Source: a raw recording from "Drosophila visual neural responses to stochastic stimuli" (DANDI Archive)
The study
The authors image neurons of the motion-detection circuit in the optic lobe of living fruit flies viewing visual stimuli. They alter ion channel expression in single cell types to ask how input timing sets the speed tuning of motion detection. Mi1 is a medulla neuron that excites T4, the direction-selective cell for light edges.

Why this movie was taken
It is one of many recordings of Mi1 activity in control and manipulated flies. This female carries RNAi against a nicotinic acetylcholine receptor in Mi1 (Mi1_GC6f_nAchRRNAi). Mi1 expresses GCaMP6f, which brightens as calcium rises (excitation 930 nm). There is one greyscale fluorescence panel. The clip is an excerpt, raw frames 3621-4400 of 11576, with 4 averaged per frame: 195 frames about 0.31 s apart, 0 to 59.69 s from the clip start. Timing uses the stated 13 Hz; a header saying 3 Hz is taken to be an error. Averaging hides faster changes. The stimulus and its times are not stored; horizontal stripes or uniform flicker are probably stray light. Frames appear already motion-corrected, so black margins or jumps may occur. Contrast is fixed within this movie only; bleaching is uncorrected; scale is not recorded; orientation may be rotated or mirrored.

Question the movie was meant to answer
How does calcium in Mi1 neurons with this receptor knocked down vary over time during visual stimulation, and where in the imaged field?

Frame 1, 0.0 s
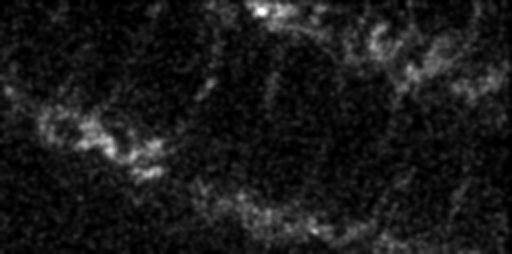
These are Mi1 neurons in the medulla of a living fly's optic lobe. Each visual column has one Mi1, whose neurite runs through the medulla and arborises in layers M1, M5 and M9-10. From other work, light reduces glutamate release from L1, which relieves inhibition of Mi1. Mi1 then depolarises and releases acetylcholine onto T4 dendrites in M10, supplying part of the timed input from which T4 computes direction. Mi1 also receives cholinergic input, including from L3 and L5. Here RNAi targets a nicotinic receptor subunit within Mi1, so the experiment asks how weakening fast cholinergic excitation changes the cell's response in size or timing. Knockdown strength cannot be judged from this recording.

GCaMP6f fluorescence marks two bands of Mi1 arbors, with faint neurites crossing the dark layers between them, as expected for columnar cells arborising in separate strata. Which strata these are is uncertain without orientation or scale. Calcium signal is uneven: a few terminals are bright at the edge of one band and in a cluster of the other, while neighbouring arbors are dim. One frame cannot separate active columns from differences in indicator expression or focal depth, so this is only a baseline for later changes.

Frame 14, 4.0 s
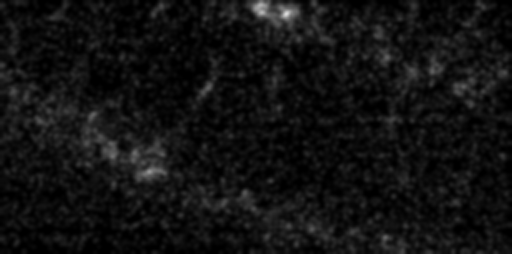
Mi1 calcium crests twice and then drops across most of the imaged columns by the end of this interval. GCaMP6f signal rises in both strata and in the connecting neurites around 1.2 s and again at 2.2-2.8 s. It almost halves in a single step at 3.1 s, recovers partly at 3.4 s, chiefly in the innermost lower cluster, its neighbour and the bright terminals of the opposite band, then falls again by 4.0 s, leaving many arbors close to background. Falls within about 0.3-0.6 s are plausible for calcium clearance plus GCaMP6f decay. A darker stimulus could cause them, by restoring L1's glutamatergic inhibition of Mi1, but without stimulus times this is a guess. The arbor pattern stays equally sharp at 3.1 s, so a general loss of focus is a poor explanation for that step.

The columns do not follow one time course. By 2.8 s the outer arbors of the lower cluster have already dimmed, while its innermost terminal, the bright cluster in the opposite band and the neurite running between them are strong. These parts probably belong to the same Mi1 cell or neighbouring cells, with calcium elevated along the column. This staggered fall suggests local activity, beyond the fixed expression differences the first frame could not exclude.

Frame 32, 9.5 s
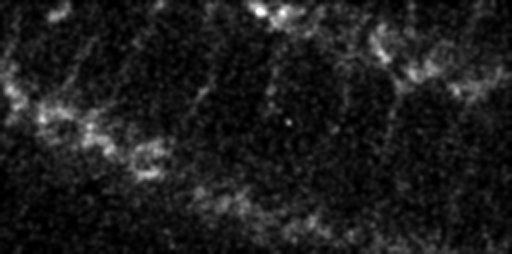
Mi1 cells stay at low calcium for about 4.6 s, then nearly all the imaged columns rise together. GCaMP6f sinks further to a minimum near 6.8 s, when even the lower cluster is close to background, and is just as low again at 8.3 s. By 9.5 s both strata and several connecting neurites are bright, and the lower arbors resolve into a row of repeated clusters, probably one per column. The outermost columns, dim throughout the first crest, now join: their lower terminals, a neurite and a terminal in the opposite band brighten strongly from 8.9-9.2 s.

A rise this widespread within 0.9 s suggests shared drive, perhaps a brightening stimulus that relieves L1's glutamatergic inhibition across many columns. The newly recruited outer columns show that the drive reaches cells that were not excited before. If so, the knockdown leaves Mi1 able to respond, though its size and timing cannot be judged without controls. The same arbors return in place, which argues against lasting focus drift but not a brief movement in depth.

The bright terminals at the edge of the upper band stay visible throughout and brighten from 7.1 to 8.0 s, peaking at 7.7 s, while the lower clusters gain far less. This is consistent with locally different input or higher resting calcium or expression.

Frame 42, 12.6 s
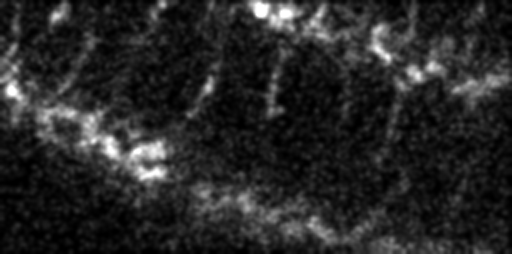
Mi1 cells hold calcium well above the earlier trough but modulate it, with two peaks about 2.4 s apart. GCaMP6f brightens further by 10.2 s in both strata and the connecting neurites, then stays on a slightly lower plateau to 11.7 s. It dips in one step at 12.0 s, by about a quarter to a third in most lower arbors and the opposite band, and recovers at the next step. The dip stays above the 6.8 s minimum. A drop and recovery this brief and this widespread fits a momentary weakening of shared drive, perhaps a flicker in light. Arbor detail stays sharp in the dip, so a general loss of focus is less likely.

The second peak is not a copy of the first. At 10.2 s calcium is high along the whole row of lower clusters, whereas at 12.6 s the innermost cluster is strongest and the ring-shaped arbor farther along is somewhat weaker. Columns therefore probably combine shared drive with local input. The dark centre of that ring probably holds unlabelled neurites of the same column, with Mi1 branches around them.

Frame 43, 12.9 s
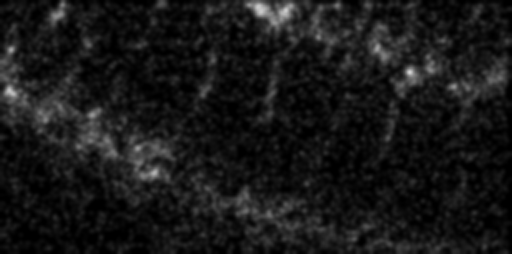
Mi1 calcium appears to fall across many columns within a single 0.31 s step, ending the second peak almost as soon as it formed. GCaMP6f signal drops most in the lower clusters, which lose over half their signal, and it also weakens in the opposite band and in several connecting neurites. The bright edge terminals lose somewhat less, about 40%. A darker stimulus restoring L1's inhibition could stop calcium entry in many columns together. Losing about half the signal in 0.31 s is close to the fastest fall GCaMP6f can report, with a half-decay near 0.3 s in hippocampal dendrites (PMC5138832), so calcium itself must have dropped abruptly.

Movement in depth is possible but not the leading explanation. The ring-shaped arbor is harder to follow, but overall the arbors keep their fine detail while dimming in place, and both strata fall together. One neurite near the far end of the upper band keeps most of its signal, so calcium did not change equally everywhere. One frame cannot show whether the decline lasts.

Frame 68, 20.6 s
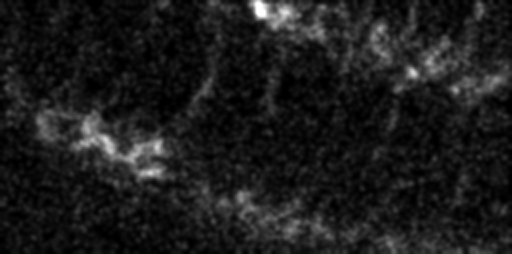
Mi1 calcium stays low after the drop, then builds back over about 5 s, starting in one part of the lower row. GCaMP6f falls further by 14.2 s, so the decline outlasted a single step, which weakens brief movement as its full explanation. The outermost columns fade most slowly, taking about 2 s. By 15.4 s the innermost cluster and the near edge of its neighbour have brightened while arbors farther out remain near background. The neighbouring cluster and the ring-shaped arbor follow by 18.2 s and strengthen to 20.0 s. Most of the opposite band, dim at 16.6 s, also recovers. At 20.3 s signal drops by about a third in most columns of both strata, then returns by 20.6 s, probably a momentary weakening of shared drive.

The build-up is slower and more staggered than the shared rise near 9 s. Columns probably receive different changes in light, or local excitation that differs between them; calcium clearance and indicator kinetics alone would not set so slow a rise. However, arbor outlines sharpen as they brighten, and the outermost arbors, bright at 12.9 s, are now faint, so slow movement in depth could produce some of this apparent order.

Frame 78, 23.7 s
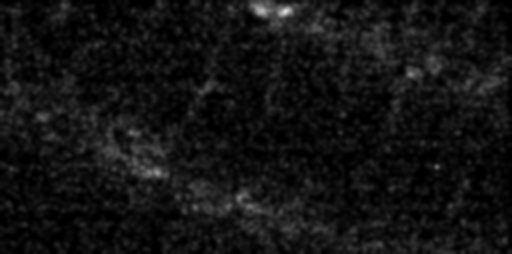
Mi1 calcium crests across both strata and then collapses in many columns, ending the slow build-up. GCaMP6f peaks at 21.5 s and again at 22.2-22.5 s in the lower clusters and the opposite band, split by a one-step dip of roughly a third at 21.8 s that both strata share, as if common drive briefly lapsed. A neurite near the far end brightens enough to be followed most of the way between the strata, consistent with calcium rising along the length of a columnar cell.

The fall takes about 1.5 s, a plausible pace for shared drive being withdrawn, perhaps by darkening, with calcium clearance and indicator decay following. The ring-shaped arbor is almost gone by 22.8 s, while the innermost cluster is still bright; that cluster fades by 23.7 s. It also rose first, so a single edge sweeping across the columns is a poor fit. Longer excitation there, or simply more indicator or higher resting calcium, fits better. The innermost outlines and several neurites stay recognisable through 23.1 s, favouring falling calcium over defocus, though some depth movement remains possible.

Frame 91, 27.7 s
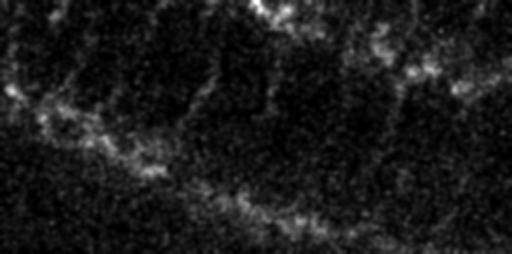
Mi1 calcium bottoms out near 24.3 s, then rises first and most strongly in the outermost columns, which had been faint through the previous crest. GCaMP6f in their lower terminals more than doubles in one step at 24.6 s, joined by two neurites and a terminal in the opposite band, and holds a plateau from 25.5 to 26.5 s. Elevation along whole columns suggests local excitation there, perhaps light reaching their part of the visual field.

The rise weakens with distance from those columns. The ring-shaped arbor and its neighbour brighten clearly by 25.2 s, but the innermost cluster gains little and loses it by 25.8 s, when even the usually bright upper-band terminals fade. That graded pattern argues against one uniform drive, but newly sharp neurites beside fading terminals could also mean tissue tilting or shifting in depth.

From 26.8 s the outermost columns, ring and neighbour fall back towards baseline, while the innermost cluster and upper band, already low, change little. At 27.7 s signal about doubles in one step in the inner clusters, ring and upper band, while the outermost terminals remain below their plateau. Shared drive has probably resumed, now favouring the inner columns.

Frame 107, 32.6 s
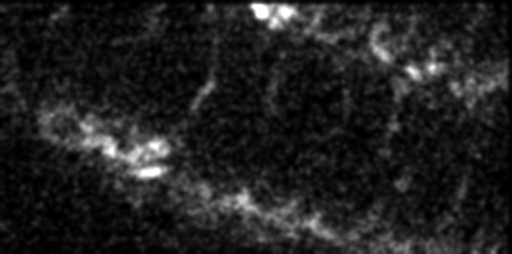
Mi1 calcium stays above its earlier troughs while its strongest signal moves from the outer columns to the inner ones. GCaMP6f rises across both strata by 28.6 s, when the ring-shaped arbor and outermost terminals are bright. The outermost terminals then fade by 30.2 s and stay weak. The innermost cluster instead climbs to a peak at 29.8 s, loses about a third of its signal in a shallow, widespread dip lasting to 31.1 s, and becomes brightest at 32.6 s, along with the bright terminals at the edge of the opposite band. Those terminals are the least affected by the dip. Farther along the lower stratum, arbors dim by 30.8-31.1 s and recover by 32.6 s.

This reverses the outer-column bias near 26 s. Columns probably share a fluctuating drive, which would explain the common dip and recovery, while local light or synaptic input sets which respond most. The ring's dark centre remains recognisable as its branches dim, favouring lower calcium there over defocus. A slow tilt could still lower the outer columns and raise the inner ones together.

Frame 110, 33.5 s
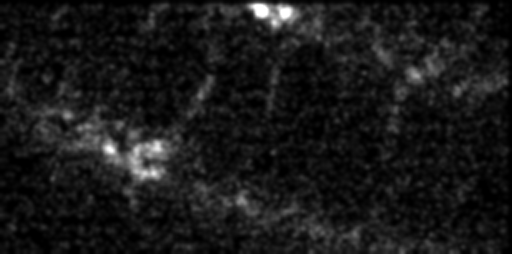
Mi1 calcium begins another widespread decline, least marked in the innermost cluster and the terminals at the edge of the opposite band. GCaMP6f holds fairly steady to 32.9 s, then falls stepwise by 33.5 s in the ring-shaped arbor, the arbors farther along the lower stratum and most of the opposite band. This pace is compatible with shared drive being withdrawn, perhaps by darkening, followed by calcium clearance and indicator decay. The innermost cluster dims too but remains the strongest in its stratum, as in the fall near 23 s, which fits longer local excitation, higher resting calcium or more indicator there.

Movement in depth probably contributes. The innermost cluster changes form as it dims, from two separate lobes to a C-shaped arbor around a dark centre, and a curved neurite rising from the far part of the lower stratum is traceable only at 32.9-33.2 s. Mi1 branches would not remodel this quickly, so a slightly different section through them, or uneven calcium among branches, is likelier.

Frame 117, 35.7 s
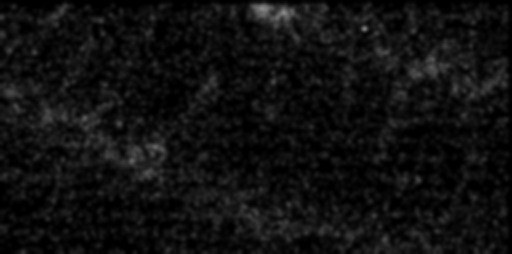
Mi1 calcium keeps falling, and by 35.7 s the columns that had held out longest have joined the trough. GCaMP6f in the innermost cluster and its neighbour weakens over about 2 s, and the terminals at the edge of the opposite band lose most of their brightness too. Far arbors of that band, already dim, change much less. So slow a decline exceeds indicator decay alone, so excitation of these inner columns is probably withdrawn gradually, perhaps as light dims. The fading edge terminals show that high expression alone does not explain their earlier brightness.

The fall is not smooth: the lower clusters nearly vanish at 34.2 s and partly return by 34.5 s. A brief darkening is possible, but movement in depth is at least as likely for one step. The innermost arbor keeps its dark gap through 35.1 s and the neurite above it stays in place, which favours falling calcium over lasting defocus. Its more ring-like outline at 35.4-35.7 s suggests that a small depth shift contributes.

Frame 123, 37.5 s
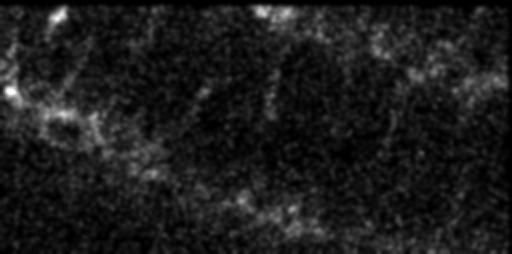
Mi1 calcium climbs out of the trough over about 1.8 s, most strongly in the outermost columns. GCaMP6f rises modestly in the innermost cluster by 36.0 s, then in the outermost lower terminals from 36.6 s. Their apparent counterpart in the opposite band goes from barely visible to one of the brightest by 37.2 s, while a neurite between the strata becomes traceable. Calcium is therefore probably rising throughout these columnar cells, including their connecting neurites. The innermost cluster has gained little by 37.5 s, so drive probably favours the outer columns, perhaps through brighter light in their part of the visual field.

This resembles the outer-column bias near 26 s, but the edge terminals of the opposite band now brighten rather than fade, and arbors along the far lower stratum recover too. A simple tilt therefore explains this episode less well. The ring-shaped arbor's outline emerges abruptly at 37.5 s, so a small depth shift may still add to its calcium rise.

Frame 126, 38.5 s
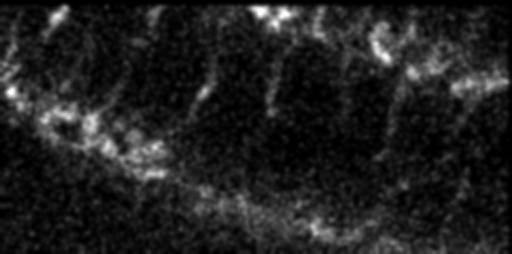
Mi1 calcium rises across nearly all the imaged columns within about a second, so the recovery that began in the outer columns becomes general. GCaMP6f brightens by 37.8 s in the ring-shaped arbor, its neighbour and parts of the opposite band. It strengthens in the innermost cluster by 38.2 s, and several neurites become traceable between the strata. The outermost lower terminals, which led the recovery, gain nothing more and dim slightly by 38.5 s. Excitation has probably broadened from their columns to the rest, perhaps as brightening light reaches more of the visual field and relieves L1's inhibition.

Movement in depth probably exaggerates the rise. The neurite above the ring, clear at 37.8 s, fades while another emerges from the neighbouring cluster by 38.5 s, and arbor outlines sharpen as the gaps between them darken. Neither neurite would appear or vanish this quickly, but both strata brighten together, which fits shared drive better than a simple tilt.

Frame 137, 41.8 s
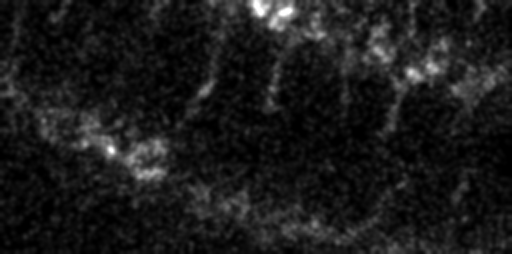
Mi1 calcium dips across both strata, surges for a single step, rebuilds more slowly, and then withdraws from the outer columns while the inner ones hold on. GCaMP6f drops nearly everywhere by 39.1 s, including the terminals at the edge of the opposite band. At 39.4 s it jumps by roughly 40-80% in both strata, making the ring-shaped arbor and its neighbour the brightest they have been, then falls back by 39.7-40.0 s, furthest in the innermost cluster. It rebuilds to another peak near 40.6-40.9 s, with several neurites bright between the strata. A jump and fall this brief in both strata fits a short burst of shared drive.

The fall after 40.9 s is selective. The ring-shaped arbor and outermost terminals fade most of the way to baseline by 41.8 s, while the innermost cluster dims less, the edge terminals stay bright and the neurites near them remain traceable. Excitation probably now favours the inner columns, or they clear calcium later, repeating the outer-to-inner shift near 26-32 s. A recurring tilt could mimic this: the neurite rising from the ring's neighbour comes and goes between 40.3 and 40.9 s, and the ring loses its outline as it dims.

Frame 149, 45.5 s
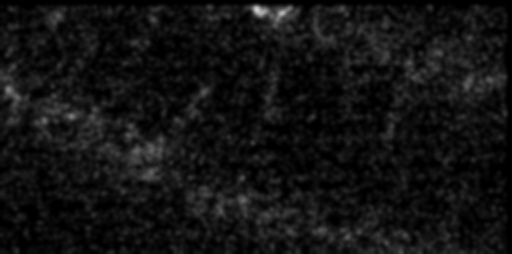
Mi1 calcium surges once more and then collapses in the inner columns and the opposite band, settling into a trough that lasts to the end of the interval. GCaMP6f brightens by 42.5 s in the innermost cluster, its neighbour, the far lower stratum and parts of the opposite band, while the ring-shaped arbor regains its outline, so the outer columns' withdrawal was brief.

The innermost cluster loses half its signal in one step at 42.8 s, and most of the opposite band falls with it. The ring and outermost terminals instead brighten slightly at 43.1 s, when the ring's dark centre is clear. The ring then fades by 43.7 s, whereas the outermost terminals decline slowly to about 45.5 s. This reverses the earlier falls, in which inner columns held out longest, so fixed differences in expression or clearance cannot set the order. Changing local drive probably does, perhaps darkening that reaches inner columns first.

A motion-correction margin appears at 43.1 s, just after the inner columns fell, so tissue movement may contribute. Several neurites remain traceable, however, favouring genuinely low calcium through the later trough.

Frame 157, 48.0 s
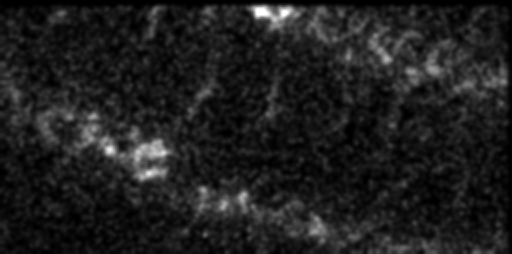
Mi1 cells stay in the calcium trough for about 1.6 s more, then most imaged columns rise together within about 0.9 s. GCaMP6f is still low at 47.1 s after a small, unsustained gain in the innermost cluster. By 47.7 s that cluster and its neighbour have brightened. By 48.0 s the ring-shaped arbor, the far lower stratum, the opposite band and its edge terminals have joined. Involvement of both strata suggests shared drive returning, perhaps brightening that relieves L1's inhibition, as proposed for the rise near 9 s.

The outermost terminals do not join and are weaker than at 46.5 s, so this recovery favours inner columns, unlike that near 37 s. Drive therefore probably differs across columns.

Outlines sharpen most in the last step, and one far neurite fades as others strengthen, so a depth shift may exaggerate the rise. However, the innermost arbor keeps its two lobes and dark gap from 46.5 s onward, and nearby neurites stay in place, favouring a real calcium increase there.

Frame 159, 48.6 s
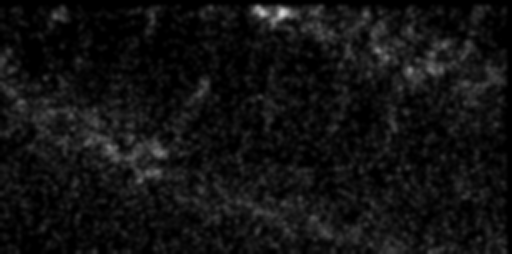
Mi1 calcium holds near its peak for one more step, then appears to fall in nearly every imaged column within 0.31 s, so the recovery that began near 47 s is short-lived. At 48.3 s GCaMP6f is still strong in the innermost cluster, its neighbour and the edge terminals, and a far neurite can be followed most of the way between the strata. By 48.6 s the lower clusters, the opposite band and its edge terminals have all lost about half their signal. The outermost terminals, which never joined this recovery, change least.

So even a loss in both strata suggests that shared drive weakened, perhaps through darkening that restores L1's inhibition. As at 12.9 s, the drop is close to the fastest GCaMP6f could report. A focus shift may contribute, since the ring-shaped arbor is already indistinct at 48.3 s, before the main fall, and the far lower arbors become a faint, diffuse band. However, the innermost arbor's two lobes and the neurite near it stay in place and the remaining arbor detail is not blurred, so an abrupt calcium decline is the likelier cause.

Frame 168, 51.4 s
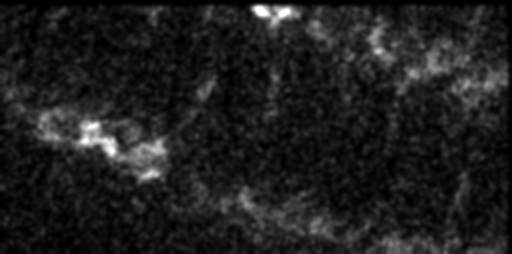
Mi1 calcium stays low for just over a second, then most imaged columns climb together over about 1.6 s. GCaMP6f makes a small, unsustained gain around 48.9-49.2 s and reaches its minimum at 49.8 s. The fall at 48.6 s therefore lasted, which weakens brief movement as its full explanation. The ring-shaped arbor and the innermost cluster's neighbour brighten first, by 50.5 s. The innermost cluster follows from about 51.1 s, and the steepest gain comes at 51.4 s, when the edge terminals and much of the opposite band are also bright and two neurites near the inner columns are clearer.

A rise through several steps in both strata fits returning shared drive, perhaps brightening that relieves L1's inhibition. Local input probably shapes it: the neighbour leads and now outshines the innermost cluster, while the outermost terminals stay close to baseline, as in the recovery near 48 s.

The ring keeps its dark centre as its branches brighten, favouring a real calcium rise. A faint rounded arbor and a far neurite emerge only in the last step, so a small depth shift may contribute.

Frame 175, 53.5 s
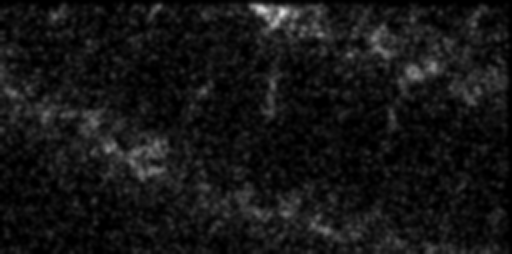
Mi1 calcium holds a plateau in most columns for about 0.9 s, then drains over about 1.2 s, led by the ring-shaped arbor and its neighbour. GCaMP6f stays high to 52.3 s in the inner columns and the opposite band, while the strongest lower signal passes from the neighbouring cluster to the innermost one. The ring dims steadily through the plateau, and by 52.9 s it and the neighbour have lost about 40% of their signal, when the innermost cluster is still bright; that cluster dims through 53.2 s and is weak by 53.5 s. The opposite band declines too, and its edge terminals dim but remain its brightest part. The outermost terminals stay near baseline throughout.

Shared drive is probably being withdrawn, perhaps by darkening, with local excitation lasting longer in the inner column. This order matches the falls near 23 and 33 s but reverses that near 43 s, so it is not fixed.

Neurites between the strata stay traceable at 53.2 s, and one persists to 53.5 s, favouring falling calcium over general defocus. The ring loses its outline as it dims, however, so a depth shift may exaggerate its early loss.

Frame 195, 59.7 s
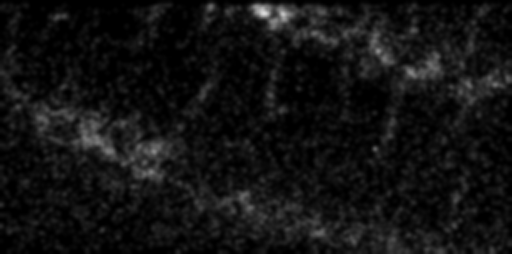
Mi1 calcium drains in steps for another 2-3 s, bottoms out around 56.3-57.5 s, then recovers across nearly all the imaged columns within about 1.3 s. GCaMP6f in the innermost cluster drops by 53.8 s, rebounds slightly to 54.8 s, then sinks to its minimum, and even the edge terminals of the opposite band dim strongly. The partial rebound shows that this long decline is more than indicator decay: weak drive probably lingers before it is fully withdrawn. The outermost lower terminals stay faintly visible in the trough, when the innermost cluster is near background.

Signal rises in both strata at 58.2 s, and by 58.8 s it is strongest in the innermost cluster, its neighbour and the edge terminals, which fits shared excitation returning, perhaps with brightening light. This crest is smaller than the earlier ones. By 59.7 s the lower clusters have partly dimmed, yet several neurites are easier to trace and the innermost arbor looks more ring-like, so a small depth shift probably contributes.

The clip thus ends with Mi1 calcium still fluctuating: the knockdown does not abolish activity, but without stimulus times or matched controls its effect on size or timing remains unknown.

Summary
Mi1 neurons carry light-driven excitation through the medulla to T4. From other work, brightening lowers glutamate release onto Mi1 dendrites, and the resulting response needs both glutamate-gated and GABA-gated inhibition in the circuit (PMC6845231). Cholinergic inputs such as L3 also reach Mi1 (PMC8967382), and the RNAi targets one of their receptors. GCaMP6f reports calcium in two strata of Mi1 arbors and the neurites between them.

Calcium rose and fell repeatedly and irregularly. It fell at about 3.1-4.0 s and was low to 8.6 s, then rose broadly by 9.5 s and stayed high to 12.6 s. Further elevations came near 20-22, 28-33, 37-42, 48, 51-52 and 59 s, with troughs near 14-16, 24, 34-36, 44-47, 50 and 57 s. Brief one-step dips (3.1, 12.0, 20.3 and 21.8 s) and a one-step surge (39.4 s) affected both strata. Most columns joined these changes, which suggests shared drive, probably changing light. Columns also differed: outer ones dominated near 26 and 37 s and were silent in several other crests, and inner ones dominated near 32 and 48 s, so local input probably adds to the shared drive. Abrupt falls at 12.9 and 48.6 s roughly halved most signals without blurring the arbors, so they probably report calcium, though small depth movements may add to some changes.

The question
Partly answered. Mi1 calcium fluctuates over seconds in both strata, with larger relative changes in the lower clusters than in most of the opposite band. The edge terminals of the opposite band are usually brightest. Frames at 10.2, 12.6 and 40.9 s show widespread elevation; 35.7 and 45.5 s show troughs in which those edge terminals remain the brightest part. Arbors recover in the same places, supporting real calcium changes over lasting focus drift. Knockdown cells are therefore active, but stimulus responses cannot be separated from spontaneous activity. A control fly from the same dataset also shows irregular swings over seconds, so these are not peculiar to the knockdown. Without stimulus times, matched groups of flies or proof of knockdown, any effect on response size, speed or tuning remains unknown.

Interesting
1. The order in which columns lose calcium changes: the innermost cluster outlasts the ring-shaped arbor farther out near 23, 33 and 53 s, but falls before it and the outermost terminals near 43 s. This could reflect local light or synaptic input. Moderate confidence, because tilt could contribute. Test with known stimuli, mapped receptive fields and a calcium-insensitive reference fluorophore.

2. The edge terminals follow the innermost lower cluster closely over the clip, as expected if they share a column or local drive, yet they stay bright when lower arbors dim (45.5 s) and brighten most at 7.7 s. Mi1 compartments may regulate calcium differently, or these terminals may belong to other columns or hold more indicator. Low confidence. Test by labelling single Mi1 cells and imaging both strata with voltage and calcium indicators.

3. Some declines last about 2 s (outermost columns at 13-15 s, edge terminals at 34-36 s), with half-times near 1 s, longer than GCaMP6f decay, while other falls halve the signal in 0.3 s. Slow indicator kinetics cannot explain the slow ones, so drive may fade slowly there, or Mi1 may adapt or clear calcium slowly, perhaps altered by the knockdown. Moderate confidence in the slowness, low in its cause. Test with light steps in control and knockdown flies, with voltage imaging.

